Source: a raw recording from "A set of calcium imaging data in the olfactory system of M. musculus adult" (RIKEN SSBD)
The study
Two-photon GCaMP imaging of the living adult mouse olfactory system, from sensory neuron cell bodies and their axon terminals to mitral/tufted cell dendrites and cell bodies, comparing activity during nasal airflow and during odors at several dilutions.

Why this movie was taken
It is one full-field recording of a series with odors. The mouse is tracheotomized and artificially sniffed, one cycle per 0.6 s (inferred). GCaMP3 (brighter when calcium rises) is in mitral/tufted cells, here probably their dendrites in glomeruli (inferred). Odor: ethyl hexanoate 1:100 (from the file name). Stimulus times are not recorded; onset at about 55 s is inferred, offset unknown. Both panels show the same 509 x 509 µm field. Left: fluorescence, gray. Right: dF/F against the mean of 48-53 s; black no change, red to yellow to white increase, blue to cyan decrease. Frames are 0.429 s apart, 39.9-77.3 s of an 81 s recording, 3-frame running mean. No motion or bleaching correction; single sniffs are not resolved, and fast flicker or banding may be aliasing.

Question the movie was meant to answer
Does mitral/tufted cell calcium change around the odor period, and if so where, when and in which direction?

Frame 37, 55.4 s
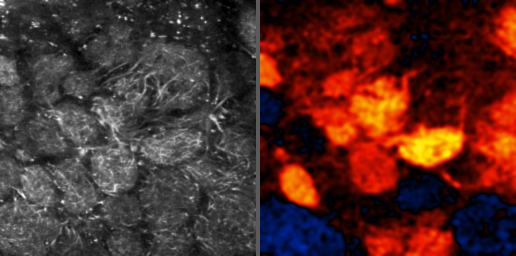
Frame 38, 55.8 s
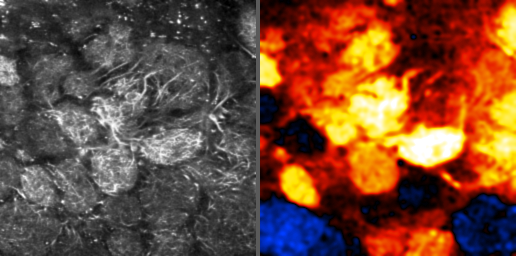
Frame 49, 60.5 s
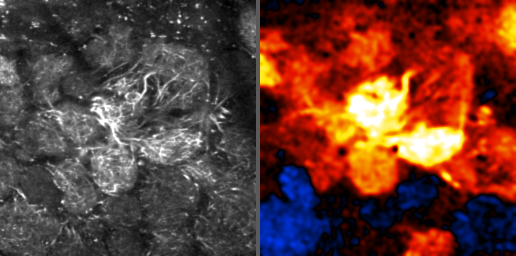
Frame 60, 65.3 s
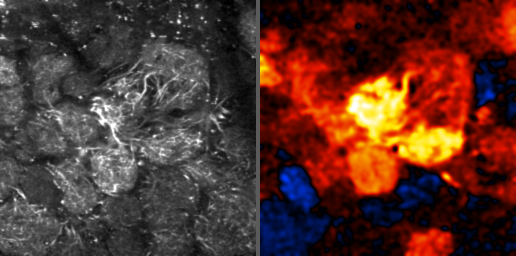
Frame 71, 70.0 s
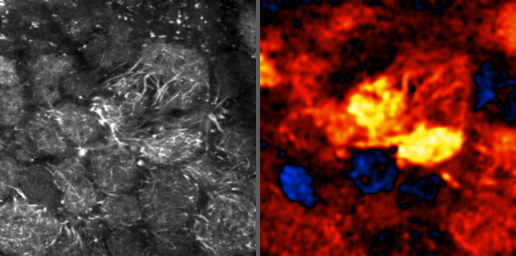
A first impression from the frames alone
Two neighbouring glomeruli appear to alternate: one is low whenever the other is high. Frames: at 55.4-55.8 s, with the oval strongly active, a patch at the place of the glomerulus above it looks dark to slightly low although tissue around it is excited. Once the oval drops below baseline (57.5-70 s) this neighbour is weakly raised. After the oval switches on again it turns slightly low (visible about 73.9-77.3 s). The notes treat the last dip as background-sized, but three phases with opposite sign are more suggestive than any one. Inference: local inhibition through short-axon or periglomerular cells, or two inputs with opposite dependence on odor concentration.

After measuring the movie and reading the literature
Neighbouring smell units differ in timing, perhaps independently
In 3 of 3 odor trials in one field, one spot in the mouse smell centre switched on, off and on again while its neighbour was raised only in the off period, but the neighbour was not clearly below rest in the raw signal, and four of sixteen other spots were opposed almost as strongly, so a push-pull link is untested.

What could not be shown comes first. Whether one glomerulus acts on the other is untested: there is no silencing, no sensory-input recording and no second dilution. The proposed reversal of sign is not met in the raw signal: the neighbour sits at resting level, not below, when the oval is active early (3 of 3 trials) and late (73.9-77.3 s, 3 of 3; its last frames dip beyond the pre-odor range in 1 of 3).

What is seen is reproducible. In 3 of 3 trials of one field the oval rises to +0.6 to +0.75, falls to about -0.1 for some 13 s, and returns to above +0.5. The glomerulus above it is flat, raised by about 0.18, then flat. Motion, saturation and repeated frames do not produce this, nor does the running mean, since every third frame alone gives r of -0.75 to -0.89. The running mean does blur timing to about 0.4 s.

Is the pair special? Partly. After removal of the field mean, the neighbour is the most opposed of 17 regions (0 of 16 more negative). But 4 of 16 others, away from the oval, are below -0.7, and over the later window one 339 um away equals it. Any tissue with sustained odor activity opposes an oval that is off during odor. The neighbour also rises at 67-68 s, near the inferred odor offset, with no change in the oval, and trial deviations do not co-vary, though three trials are few.

Evidence against my reading deserves weight. The neighbour's rise and fall match the oval's switching within about half a second to a second. It is the only one of 12 regions near baseline at onset that later rose clearly. Subtracting diffuse light from dark places gives an onset dip in 12 of 12 comparisons and a negative late value in 10 of 12, though the size depends on the place chosen and the late dip is weak or absent in trial _4. Pre-odor anticorrelation is unusable: mismatched trials give values as large, and sniffing aliases there.

I favour, at about 70% and by inference, two separate responses to changing concentration: a sensitive glomerulus shut down at high dose beside a weak, delayed one. Local inhibition keeps about 18%. Non-monotonic dose responses in such glomeruli (PMC11908152) and diverse input dynamics (PMC8059884) are published; the particular within-trial sequence was not found. The source paper was not found.

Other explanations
(1) Local or shared interglomerular inhibition of the neighbour while the oval or other early glomeruli are active (about 18%). For: 12 of 12 corrected onset dips, 10 of 12 corrected late values negative, matched switching, strongest opposition in the field. Against: no dip in the raw signal (3 of 3 trials), a change at 67 s with no oval change, late dip missing in trial _4. Untested: needs activation or silencing of the oval.
(2) Out-of-focus light makes the raised phase (about 7%). Against: +0.10 to +0.28 remains at 57.5-60 s in 12 of 12 comparisons with the four dark references. For: using the narrow strip between oval and flank, it becomes -0.04/-0.05/-0.16; that strip is brighter than the neighbour and probably contains responding tissue.
(3) Motion, saturation, baseline, colour scaling, running mean or excerpting (<2%): checks. The excerpt keeps both transitions; each value is relative to 48-53 s, and the raw gray panel agrees.
(4) The neighbour suppresses the oval (about 3%): the neighbour starts to rise only after the oval's peak.
(5) Pre-odor anticorrelation as evidence of coupling: r = -0.13/-0.42/-0.52, circular-shift p near 0, but mismatched trials, a null, reach -0.52, and it is consistent in the 0.5-0.85 Hz band where 0.6 s sniffs alias. Below 0.4 Hz it is +0.08/-0.42/-0.62, so it is neither proven nor excluded.

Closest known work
Nearest: PMC11908152 (opened, passages), mitral/tufted glomeruli in awake mice; nearly half first increase then decrease with concentration, more so in sensitive ones; explained there by intra- and interglomerular inhibition. Same: opposite concentration dependence in one field. Differs: dose series, and no opposed neighbour pair in the passages read. Left as new: an on/low/on glomerulus beside a flat/raised/flat one within single trials, repeated in 3 of 3.
PMC8059884 (opened, passages): glutamate input to these cells already shows transient, facilitating, suppressive and biphasic courses, with little evidence for suppression by lateral inhibition. Same: slow diversity. Differs: 2-4 s odor, no pair analysis seen.
PMC6367436 (opened, passages): lateral inhibition from scattered glomeruli (~5%), similar rate up to 1 mm. It does not favour a nearest-neighbour link, but does not exclude one.
Abstract only, not opened: PMC6397952 (mitral/tufted cells for concentration steps up or down); PMC3578271 (juxtaglomerular onset and offset coding).

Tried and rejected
Raw three-phase reversal: not met. Pre-odor coupling: undecided because of nulls and aliasing. Trial covariance: none, three trials. Haze as sole cause: rejected with the four dark references, not with the oval/flank strip. Three other haze references (left gap, strip, lower-left glomerulus) were judged invalid because they contain responding tissue; the last gives a positive onset value (+0.22 to +0.27), the others larger dips. Distance-matched pairs are descriptive only: automatic regions split some glomeruli and are not independent. Motion, saturation, frozen frames, running mean: rejected.

